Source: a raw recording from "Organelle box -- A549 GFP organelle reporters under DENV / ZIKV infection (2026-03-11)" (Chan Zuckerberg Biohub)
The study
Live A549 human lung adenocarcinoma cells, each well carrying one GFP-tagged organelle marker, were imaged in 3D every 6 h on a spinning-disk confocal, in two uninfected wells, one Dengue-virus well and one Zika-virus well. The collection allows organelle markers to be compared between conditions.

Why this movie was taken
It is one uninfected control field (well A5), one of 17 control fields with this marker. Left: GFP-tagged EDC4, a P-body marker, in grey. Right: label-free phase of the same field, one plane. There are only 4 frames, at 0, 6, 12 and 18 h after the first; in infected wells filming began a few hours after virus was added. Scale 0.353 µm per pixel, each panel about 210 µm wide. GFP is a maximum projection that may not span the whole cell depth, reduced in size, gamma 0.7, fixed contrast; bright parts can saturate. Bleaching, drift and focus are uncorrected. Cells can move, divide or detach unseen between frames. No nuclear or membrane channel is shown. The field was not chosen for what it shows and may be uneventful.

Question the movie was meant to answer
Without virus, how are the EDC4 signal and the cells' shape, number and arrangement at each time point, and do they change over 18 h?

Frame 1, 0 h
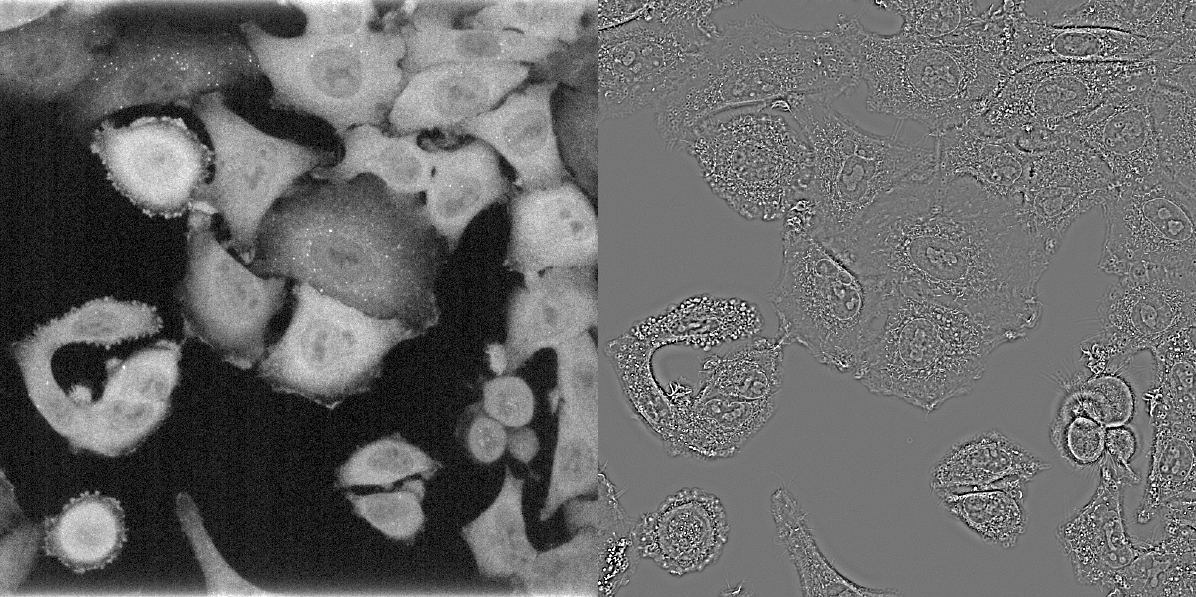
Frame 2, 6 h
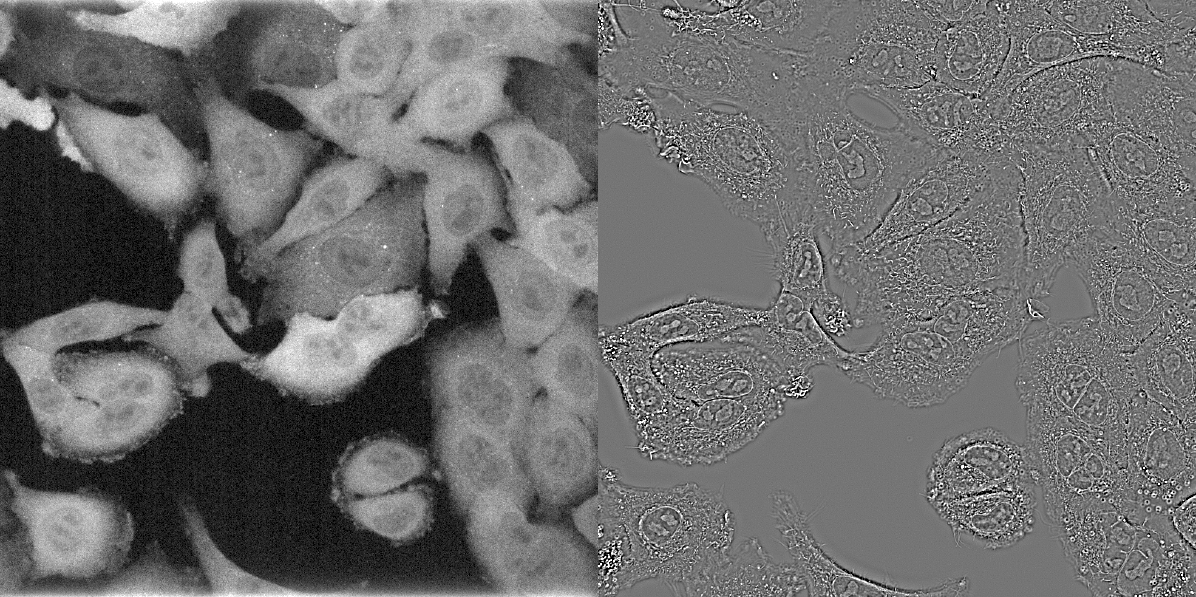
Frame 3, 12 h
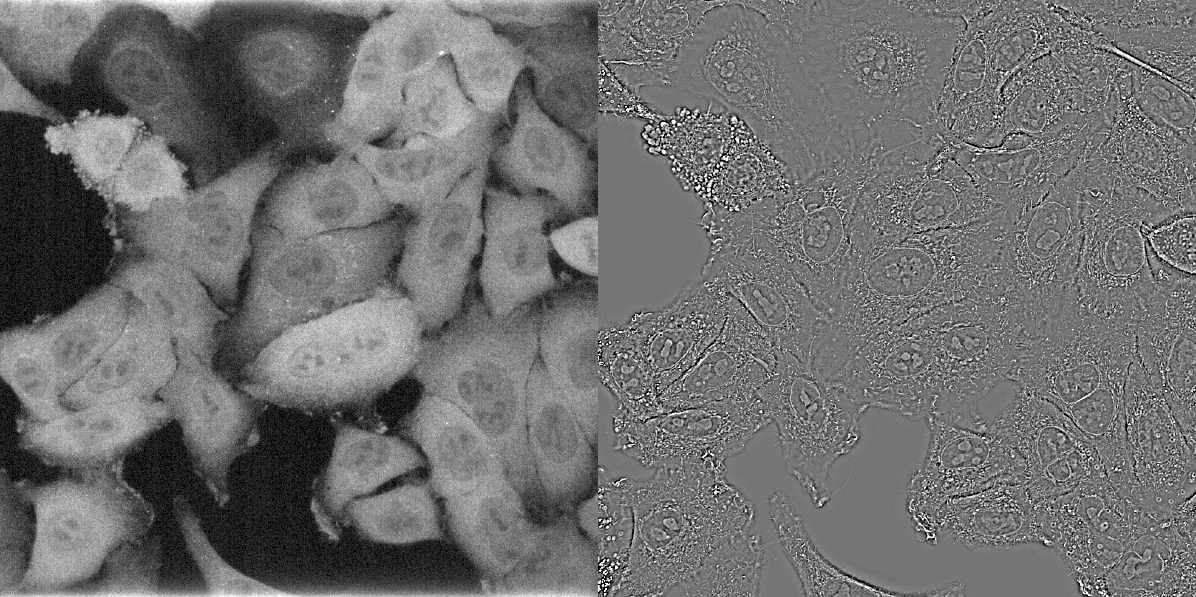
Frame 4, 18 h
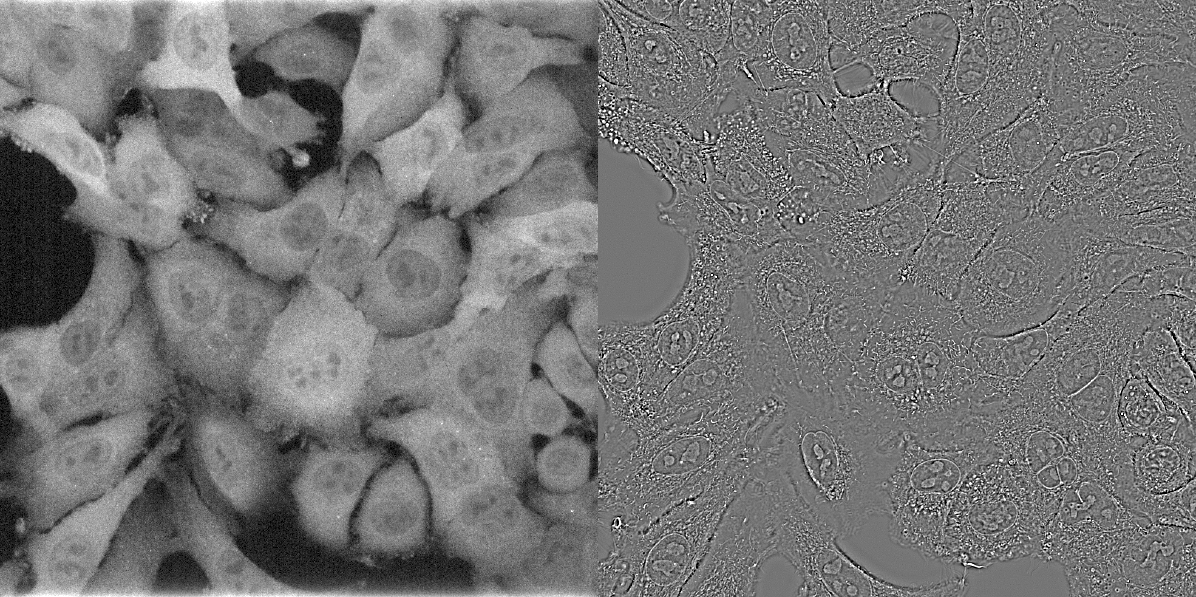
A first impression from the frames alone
Visible P-bodies decline without virus, and most of the loss comes in the first 6 h. Frames: my approximate counts of clear puncta fall from about 35 to 15, 10 and 7, while cell cover rises and the diffuse EDC4-GFP stays about as bright. More than half the loss falls in the first interval, when much ground is still open. Inference: gradual crowding alone would not obviously front-load the loss. P-bodies raised by handling, a temperature change or fresh medium before filming, then relaxing, would fit. A focal shift or thickening cells remain possible. In infected wells such a baseline drift could pass for viral P-body loss.

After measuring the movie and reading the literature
Uninfected cells' P-body spots become sparser over time
In four of four uninfected fields (two wells) of human lung cells, visible dots of the P-body protein EDC4 became about three to twenty times sparser over 18 hours, with most of the pooled loss in the first 6, so a similar drop in virus-treated wells is not by itself a viral effect; the cause is untested.

The cause of this decline is untested: no well was first imaged later, equilibrated longer or left unexposed.

P-bodies are cytoplasmic condensates of mRNA and decay factors, with EDC4 as a scaffold. The reader saw EDC4-GFP puncta become scarce in uninfected A549 cells, mainly in the first 6 h. The decline is there. In the main field, round spots number 39, 22, 14 and 13, with one or two false positives per frame. In 4 of 4 control fields, two wells, density is lower at 18 h; the fall excludes zero in three, and in B5_3 it rests largely on one spot-rich cell. Pooled density runs 22.3, 9.1, 5.1, 4.5 per 10,000 µm², while raw counts run 116, 66, 44, 46 over a doubling area.

The timing is less certain. Pooled, 75% of the loss comes in the first 6 h, interval 45-93%. No single field resolves this, A5_5 loses equally in the first two intervals, and B5_6 keeps falling. A looser detector showed only a weak fall in B5_3 and nothing usable in B5_6.

Could imaging produce it? Partly. Diffuse signal falls by 0-13% in the first interval; applied to frame-1 spots, that predicts most of the B5_6 drop and nearly half of the B5_3 drop, but little in A5. Half a pixel of blur would remove a third of spots. Against optics as the whole cause, synthetic spots are recovered equally, texture does not soften, and puncta in rare bright cells of two fields stay constant in number, signal and width, though they are partly saturated and of unknown nature. The maximum projection may miss puncta in thickening cells.

Crowding rises with time and cannot be separated. At 0 h crowded regions hold more spots than open ones in three of four fields, but the difference is resolved in two and depends on the cut-off. Mitosis clears P-bodies and G1 cells hold fewer (PMC3534667), a smaller effect than seen here.

Relaxation from handling before filming remains the largest single guess, about one in three. Medium osmolarity strongly alters DCP1A condensates (PMC12262303; PMC7948973), but the record gives no handling details.

The practical point is narrower than first written. The one Dengue field opened declines about as much as controls (22.1 to 3.8), without clear front-loading; the one Zika field drops once, then stays near 20. Neither can be read as viral without matched controls. No paper accompanies the data and searches found no report of this drift. What is new is a field-wide EDC4 decline in untreated A549 cells, a useful caution about a known kind of lability.

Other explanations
1. Dimming or bleaching (about 0.2 as main cause). Scaling frame-1 spots by each field's own diffuse ratio predicts 6 h densities 28.7, 21.4, 16.0, 7.4 against observed 11.5, 12.6, 8.5, 5.2. It explains little in A5 but most of the first drop in B5_6 and nearly half in B5_3. In the latter, and pooled at x0.87 (22.5 to 14.9 against 9.1), it is not enough alone. Constant bright-cell spots argue against it, but they are partly saturated and their nature is unknown. Light-driven dispersal is also open.
2. Focus or projection depth (about 0.15). Blur of 0.5-0.7 px would cut 116 spots to 73-53. Against: GFP texture contrast flat or slightly up, bright spots not wider; only two fields have bright cells. The texture measure is partly noise. Thickening cells can leave the projected depth unseen.
3. Crowding or growth (about 0.15). Cover rises 0.62-0.70 to 0.81-0.94 as spots fall. At 0 h, crowded regions have more spots than open ones in 3 of 4 fields, but the interval excludes zero in only 2 of 4 at the main cut-off, depends on cut-off, and B5_6 shows no difference. Weakened, not excluded.
4. Cell cycle (about 0.1). P-bodies vanish in mitosis and average 4 in G1, 7 in S/G2 in U2OS (PMC3534667): too small alone, unless synchronised.
5. Sampling of a few spot-rich cells (about 0.05 as main cause): matters in B5_3 (22.9 to 8.2 at 0 h without its two richest tiles), but the 0-18 h fall remains in all four after their removal (20.7 to 3.1; 16.5 to 3.3; 8.2 to 5.4; 14.1 to 0.0), weakly in B5_3.

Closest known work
Nearest: PMC3534667 (opened at search passages). Live GFP-Dcp1a and Hedls(EDC4)-stained U2OS: P-bodies dissolve before mitosis, reform at cytokinesis, 4±2 in G1 and 7±3 in S/G2. Same: numbers change over hours in untreated cells. Differs: tied to cell cycle; no field-wide decline after filming starts. Left as new: the field-wide decline of EDC4-GFP puncta in untreated A549 over 18 h.
PMC12262303 (opened at passages): U2OS GFP-DCP1A, 10-30 P-bodies in isotonic medium, 200-300 condensates under hyperosmotic stress. Same: a P-body marker responds to medium. Differs: imposed shock, seconds, DCP1A.
PMC7948973 (review, opened at passages): DCP1A condensation depends on osmolarity; P-bodies induced by stress. Plausibility only.
PMC9987799 (opened at passages): EDC4 interactions; no time course in passages read.
PMC7381349 (opened by term search, no match for P-bodies). PMC9770420 (opened at passages): confluence changes counts of a different organelle.
PMC4430274, PMC5752201: seen in search only.

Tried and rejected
First detectors without the edge and roundness filters had many dark-spot false positives and were contaminated by bright-punctate cells; their weaker results are reported above. After my first draft I added cell-sized tile bootstraps, removal of richest tiles, per-field dimming and a pooled interval; these lowered the front-loading, handling and anti-crowding claims, and removed my earlier wording that the Dengue field is front-loaded. Counts per cell or per volume were not made: no nuclear or membrane channel, only projections. Four listed infected fields (ZIKV_7, ZIKV_1, DENV_1, DENV_5) stayed unopened at the five-movie limit, and 13 of 17 control fields were not available. Ten literature searches over titles and abstracts found no report of baseline EDC4 drift.

